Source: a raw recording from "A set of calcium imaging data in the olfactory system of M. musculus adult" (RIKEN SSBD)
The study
The authors use in vivo two-photon GCaMP imaging at several stages of the adult mouse olfactory system (sensory neuron cell bodies, their axon terminals in glomeruli, mitral/tufted cell dendrites and cell bodies) to compare activity during nasal airflow and during odors.

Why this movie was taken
It is one of a series of short scans of the dorsal olfactory bulb recording ongoing activity in an anesthetized mouse, with no odor listed. GCaMP3 reports calcium in mitral/tufted cell dendrites in glomeruli. Both panels show the same 509 x 56 µm strip, 0.66 µm per pixel, enlarged 3x. Top: fluorescence in gray, lightly smoothed. Bottom: dF/F against the mean of the whole movie, after 5 µm blur: black no change, red +12%, yellow +32%, white +60% or more, blue -10%, cyan -20%. Because the reference is the movie's own mean, colours show departures from that mean, not from a resting baseline. 120 frames, 0.061 s apart, 0.0 to 7.3 s from recording start. Sniff times are unknown, and the airflow condition is not stated. Motion and bleaching are not corrected and detector offset is not subtracted. Individual structures are not labelled.

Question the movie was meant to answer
Without a listed odor, does calcium in mitral/tufted dendrites change over time, and if so where and with what timing across the strip?

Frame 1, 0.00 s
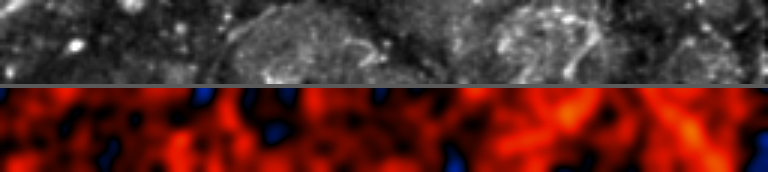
The strip crosses the glomerular layer of the olfactory bulb, where sensory axons carrying the same odorant receptor converge on the apical dendrites of mitral and tufted cells. GCaMP3 in those dendrites shows at least two rounded glomeruli, roughly 95 and 75 µm wide, and probably a third, smaller one beyond them. The brighter strands inside are likely thick dendrite branches, and the hazy fill their fine tufts. The darker gaps probably hold unlabelled juxtaglomerular cells, glia and vessels.

Glutamate from sensory axons depolarizes the tufts, and calcium enters through glutamate receptors and voltage-gated channels, while periglomerular inhibition limits the response. In other work, sensory neurons also respond to airflow pressure, so breathing can drive glomeruli without odor. The recording asks whether such ongoing activity appears here, and whether glomeruli share its timing.

At the start, calcium is uneven: the second glomerulus and the probable third average about 10–12% above their movie means, with patches near 20%, while the large first glomerulus is only about 4% up. The two may be caught during or after a burst of input, but one frame cannot show whether calcium is rising or falling. The weak, patchy elevation of 3–4% elsewhere could be noise or later bleaching.

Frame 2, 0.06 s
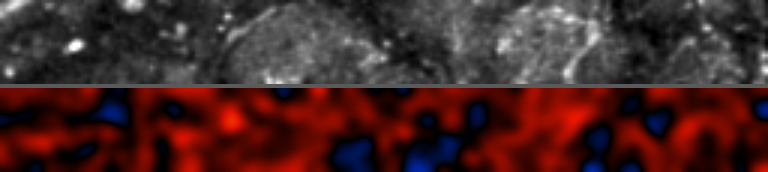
Mitral/tufted tufts in the probable third glomerulus have probably begun to lose calcium: its GCaMP3 signal falls from about 12% above its movie mean to about 4% within one frame. The second glomerulus eases from about 10% to 6%. The large first glomerulus stays at about 4%, patchily, without the shared rise that sensory input to many of its tufts would be expected to give.

The third's drop is several times the roughly 1% scatter of so large an area, and the strip's structures hold position to about 0.1 µm, so photon noise and sideways tissue movement are poor explanations. Pumps and exchangers clear calcium while GCaMP3 dims more slowly, with a decay time of about 0.2 s in beating heart cells in other work (PMC4630588). A fall this size in 61 ms is therefore possible only if the tufts started well above their resting level, which the movie mean does not show. A burst of input ending just as recording began would fit, but two frames cannot prove it.

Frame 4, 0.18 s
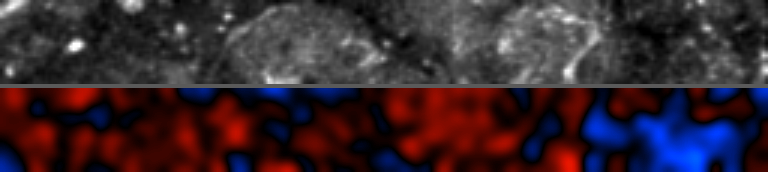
The third glomerulus now stands out from its neighbours: its mitral/tufted tufts are probably losing calcium as an earlier bout of input ends. Its GCaMP3 signal has fallen steadily, from about 12% above its movie mean at the start to 3% below at 0.12 s and 7% below at 0.18 s, deepest at about 12%. The deficit fills most of that area and reaches toward the second glomerulus. A fall in one direction over four frames is hard to blame on photon noise.

Less glutamate release, with pumps and exchangers clearing calcium, could explain it. The drop is quick for GCaMP3 but possible if the tufts began roughly 40% or more above rest, and being below the mean is not the same as being at rest. The fine strands there dim along with the haze while structures hold position, as falling calcium would produce; a focus shift confined to this one glomerulus is less likely. Being below its own mean also implies that this region is brighter at other times.

The second glomerulus is near its mean; the first shows only patchy flicker, so no event is shared by all three.

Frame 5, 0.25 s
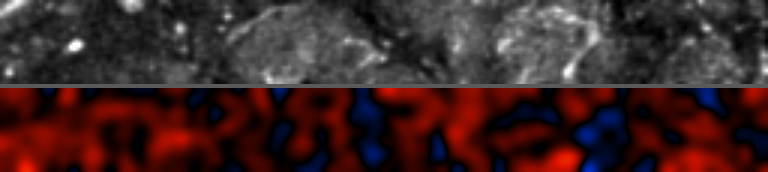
The third glomerulus regains its GCaMP3 signal within one frame, going from about 7% below its movie mean to about 5% above it across much of its area, and its tufts and strands look brighter again. Fresh glutamate from sensory axons onto many dendrites could raise calcium this quickly, since GCaMP3 brightens faster than it dims; in beating heart cells its rise takes about 60 ms (PMC4630588). The fall that came before took three frames and the rise takes one, and a quick rise after a slower fall is the shape expected of a new bout of input arriving before calcium from the last one has cleared.

Tissue movement is a weaker explanation: the strip's structures stay within about 0.2 µm, and neighbouring strands and glomeruli do not brighten with it. A change in depth limited to this glomerulus cannot be excluded.

The second glomerulus is patchy around its mean and the first still only flickers, so whatever drives the third is not yet evident in the others.

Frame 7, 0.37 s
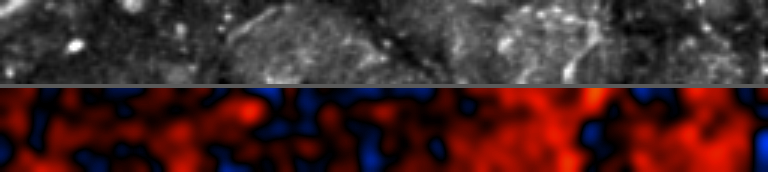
Mitral/tufted tufts in the second and third glomeruli are probably gaining calcium together, which looks like synaptic input reaching both. The third completes its rise: its GCaMP3 signal averages about 13% above its movie mean at 0.31 s, then eases to about 9%. The second climbs from about 2% to 7% at 0.31 s and 8% at 0.37 s, across most of its tuft. The large first glomerulus stays within 1–2% of its mean.

Glutamate released from sensory axons onto many dendrites at once would produce such tuft-wide rises. Breathing could supply it, with receptor-specific sensitivity sparing the first glomerulus, but sniff times are unknown. The third has now gone from one peak to the next in about 0.3 s, close to a breath in an anesthetized rodent (2–4 per second in other work, PMC7378796).

Tissue at the strip's far edge moves the other way, about 4% below its mean at the third's peak. Sideways displacement is too small to produce either change, so that tissue may belong to another glomerulus with different timing. The second and third rise within a frame of each other, too close to establish an order.

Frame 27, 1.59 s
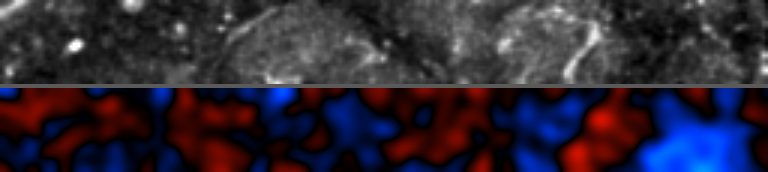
The third glomerulus is cycling steadily, and breath-timed sensory input now explains this best: its mitral/tufted tufts probably gain calcium with each breath and partly clear it before the next. Its GCaMP3 signal peaks at 0.67, 1.04 and 1.35 s, about 12–18% above its movie mean, and bottoms 5–10% below at 0.55, 0.86, 1.23 and 1.59 s. The cycle of about 0.35 s lies within breathing rates of anesthetized rodents (PMC7378796). It rises in about two frames and falls over three or four, and loses only about half of a calcium signal that must stay above rest throughout, which GCaMP3 can follow. The strip moves less than about 0.1 µm with the rhythm, far too little to produce it.

The second glomerulus follows at 0.67 s (8%) and 0.98–1.04 s (6%), then fades toward its mean. The thick dendrite on its outer flank brightens locally, low on the branch at 1.04–1.23 s and higher up from 1.35 s, outlasting the third's peaks; this may be calcium within that branch.

The first glomerulus has a weak rise of its own, about 5% at 1.10–1.17 s over half its area, fading by 1.29 s. It recurs with no later breath here.

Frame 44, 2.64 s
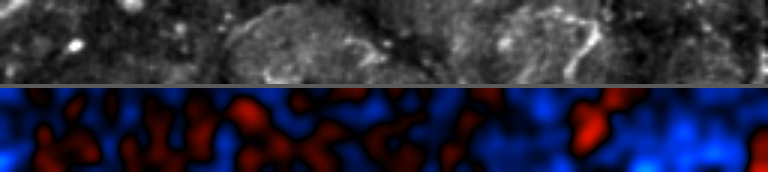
The third glomerulus keeps cycling, with no net gain or loss of calcium evident in its mitral/tufted tufts. Its GCaMP3 signal peaks about 7, 11 and 5% above its movie mean at 1.72, 2.09 and 2.39 s and falls to 8–10% below at 1.90, 2.27 and 2.58 s. Every part of the glomerulus rises and falls together inside a sharp border, as tufts sharing one receptor's input would. The peaks vary more than the troughs, so the size of each bout of input probably differs while clearance reaches much the same level.

The thick dendrite on the second glomerulus's outer flank shows slower change. Its upper part is about 10–12% up at 2.39–2.45 s and still about 9% up at 2.64 s, after the third has fallen. It shifts sideways by no more than about 0.3 µm, so local dendritic calcium is plausible, though a small change in its depth could mimic it. The rest of that tuft follows the third faintly, about 3% up at 2.02–2.15 s and 2–4% down at 2.58–2.64 s, and the first stays near its mean.

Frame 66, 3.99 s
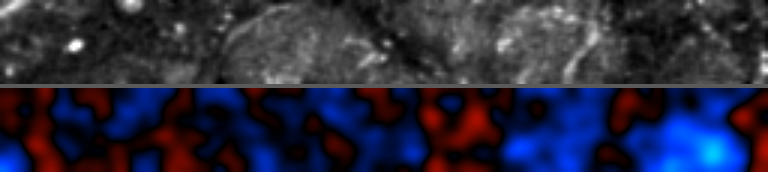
The third glomerulus keeps its fast rhythm, so breath-timed calcium entry into its mitral/tufted tufts probably continues. Its GCaMP3 signal peaks at 2.76, 3.13, 3.44 and 3.74–3.80 s, but each time less high, from about 11% above its movie mean to 4%. The troughs, 9–12% below, change little, and the last at 3.99 s reaches nearly 20% below in its deepest part. Shrinking peaks over nearly level troughs suggest weaker input per breath more than bleaching, which would lower both.

The second glomerulus still follows weakly: it is 1–2% up with the third at 2.76 and 3.07 s and about 4–5% down at 3.62–3.68 and 3.99 s, on a slowly falling level. Its thick outer-flank dendrite dims more, from about 10% above its mean near 2.76 s to about 5% below after 3.2 s, while tissue around it changes much less. Lower calcium in that branch, or a small shift in its depth, could cause this. The hazy neuropil on the second glomerulus's inner side does the opposite of the third, brightest when it dips (about 4% up at 3.86 s and 5% up at 3.99 s around its dip). The first glomerulus shows no tuft-wide response.

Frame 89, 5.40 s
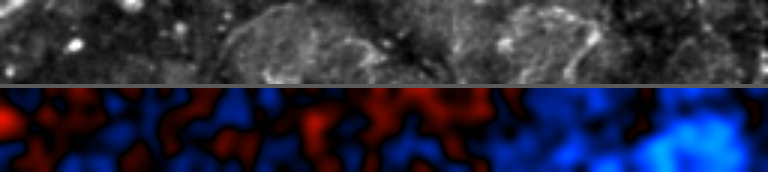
The third glomerulus ends this interval in its low phase, about 13% below its movie mean, after four more breath-like cycles. Its GCaMP3 signal peaks about 10% up at 4.11 and 4.48 s, 8% at 4.78 s and only 4% at 5.15 s, with troughs 8–13% below between them. The first two peaks recover from the small one at 3.80 s, so neither bleaching nor a steady focus drift sets their size; the amount of sensory input per breath probably varies.

The second glomerulus follows in step, faintly: about 1% up at 4.11–4.23 s, 2% at 4.78 s and 3% at 5.15–5.21 s, then 3% down at 5.40 s. The two rise within a frame of each other, so breath-timed input probably reaches both, much more weakly in the second. The hazy neuropil on the second's inner side does the reverse, 7% down at 4.85 s and 4% down at 5.21 s, then slightly above its mean as the third dips. It may be a glomerulus mostly out of focus whose input comes at another point in the breath, or one held down by lateral inhibition; structures shift too little for displacement to explain it. The first glomerulus shows no sustained tuft-wide response.

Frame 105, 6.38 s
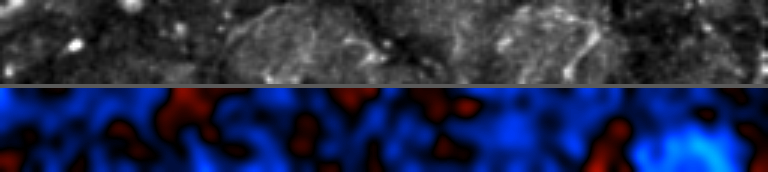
The third glomerulus is still cycling without a clear net change in mitral/tufted calcium: it is again about 12% below its movie mean, as at 5.40 s. Its GCaMP3 signal peaks about 5, 6 and 4% above the mean at 5.52, 5.83 and 6.20 s and bottoms 11–13% below at 5.71, 6.07 and 6.38 s. These peaks are lower than those near 4.1–4.5 s, so each bout of input is probably still weak, but the timing holds, as a regular breath would keep it.

The second glomerulus returns to slightly above its mean at 5.52 and 5.83 s and dips about 5–6% at 6.07 and 6.38 s, again in step with the third. The thick dendrite on its outer flank stays mostly below its mean, with no lingering rise to call dendritic calcium. Most of the strip, including tissue between glomeruli, is now about 2–3% below its mean; mild bleaching, at roughly 0.5% per second everywhere, explains that better than shared inhibition. The first glomerulus shows no tuft-wide response.

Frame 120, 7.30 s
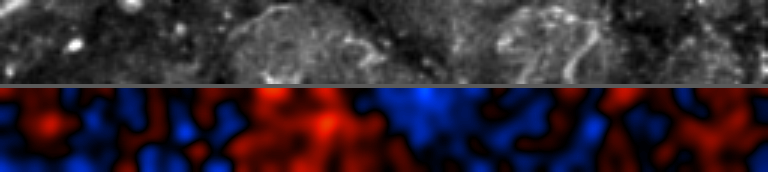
The large first glomerulus now brightens across much of its mitral/tufted tufts, probably through synaptic calcium entry. Its GCaMP3 signal averages about 3% above its movie mean at 7.18 s, 6% at 7.24 s and 5% at 7.30 s, with patches at 10–15%. About two thirds of the glomerulus is more than 5% up at 7.24 s and half at 7.30 s. This is the clearest of its few rises; the one at 1.10–1.23 s was similar in size. Glutamate from its converging sensory axons could raise calcium in many tufts together, and airflow is a possible trigger, but it has not followed the breath-like rhythm.

The third glomerulus keeps that rhythm: about 9% up at 6.56 s, 6% at 6.93 s and 11% at 7.18–7.24 s, with dips of 8–10% between, easing to 3% up at 7.30 s. The stronger peaks show that the weak ones before 6.38 s were not a steady decline. The second follows within 1–2%. The neuropil between the first and second averages 4–5% down at 7.24–7.30 s, beginning as its usual low phase opposite the third. The recording ends before the first glomerulus's decay can be seen.

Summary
In each glomerulus, sensory axons carrying one receptor type release glutamate onto mitral/tufted dendrites, and GCaMP3 reports the calcium that enters. In other work, olfactory sensory neurons respond to nasal air pressure (PMC8007577), so breathing can drive this input without odor.

The clearest activity here is a fast rhythm in the third glomerulus. Its signal cycles 21 times, about every 0.35 s (2.9 per second), from about 10% below its movie mean to 2–18% above, rising in about two frames and falling over three or four. Each fall is about 18% in 0.2 s, which GCaMP3 can follow if the tufts peak roughly 40% above rest; the movie mean is not rest. Structures move less than about 0.1 µm with the rhythm, far too little to cause it. The second glomerulus follows in step at about a quarter of the size, most strongly in the first second. The first does not follow, but rises about 5–6% at 1.10–1.23 and 7.18–7.30 s. The whole strip dims about 0.5% per second, probably through bleaching.

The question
Yes: without a listed odor, GCaMP3 fluorescence changes, and the change is local. The third glomerulus cycles strongly throughout, the second weakly and within a frame of it, and the first only rises twice. The hazy neuropil between the first and second and tissue at the strip's edge cycle nearly opposite. Dendritic calcium is the best reading, since the rhythm fills one glomerulus to its border while its neighbours and nearby bright bodies hold still; a depth movement limited to one glomerulus is unlikely but not excluded. Two companion strips show a similar rhythm, about 2.8 per second, confined to certain glomeruli and absent from dark tissue. The rate fits breathing in anesthetized rodents (2–4 per second, PMC7378796), but without sniff times the link to airflow is an inference.

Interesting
1. The strip's edge and the hazy neuropil beside the second glomerulus peak nearly half a cycle away from the third, in 19 and 20 of 20 cycles compared. They may be other glomeruli driven at another point in the breath, or held down by lateral inhibition. In other work, mitral and tufted cells lock to different sniff phases (PMC7378796). I am confident of the opposition, not of its cause. Recording respiration with a calcium-insensitive red marker, then blocking inhibition, would test it.

2. The first glomerulus rises at 1.10–1.23 and 7.18–7.30 s, over half to two thirds of its area, without joining the rhythm. This may be occasional sensory input to a receptor type little affected by airflow. Confidence is low to moderate. Longer recordings with naris occlusion, or glutamate-receptor block, would show whether it recurs and needs synaptic input.

3. The thick dendrite on the second glomerulus's outer flank has its own slower changes: about 10% up at 1.35–1.8 and 2.3–2.8 s, then below its mean from about 3.2 s. It could be calcium in one branch or a small shift in its depth. A depth stack and a red reference signal would separate these.

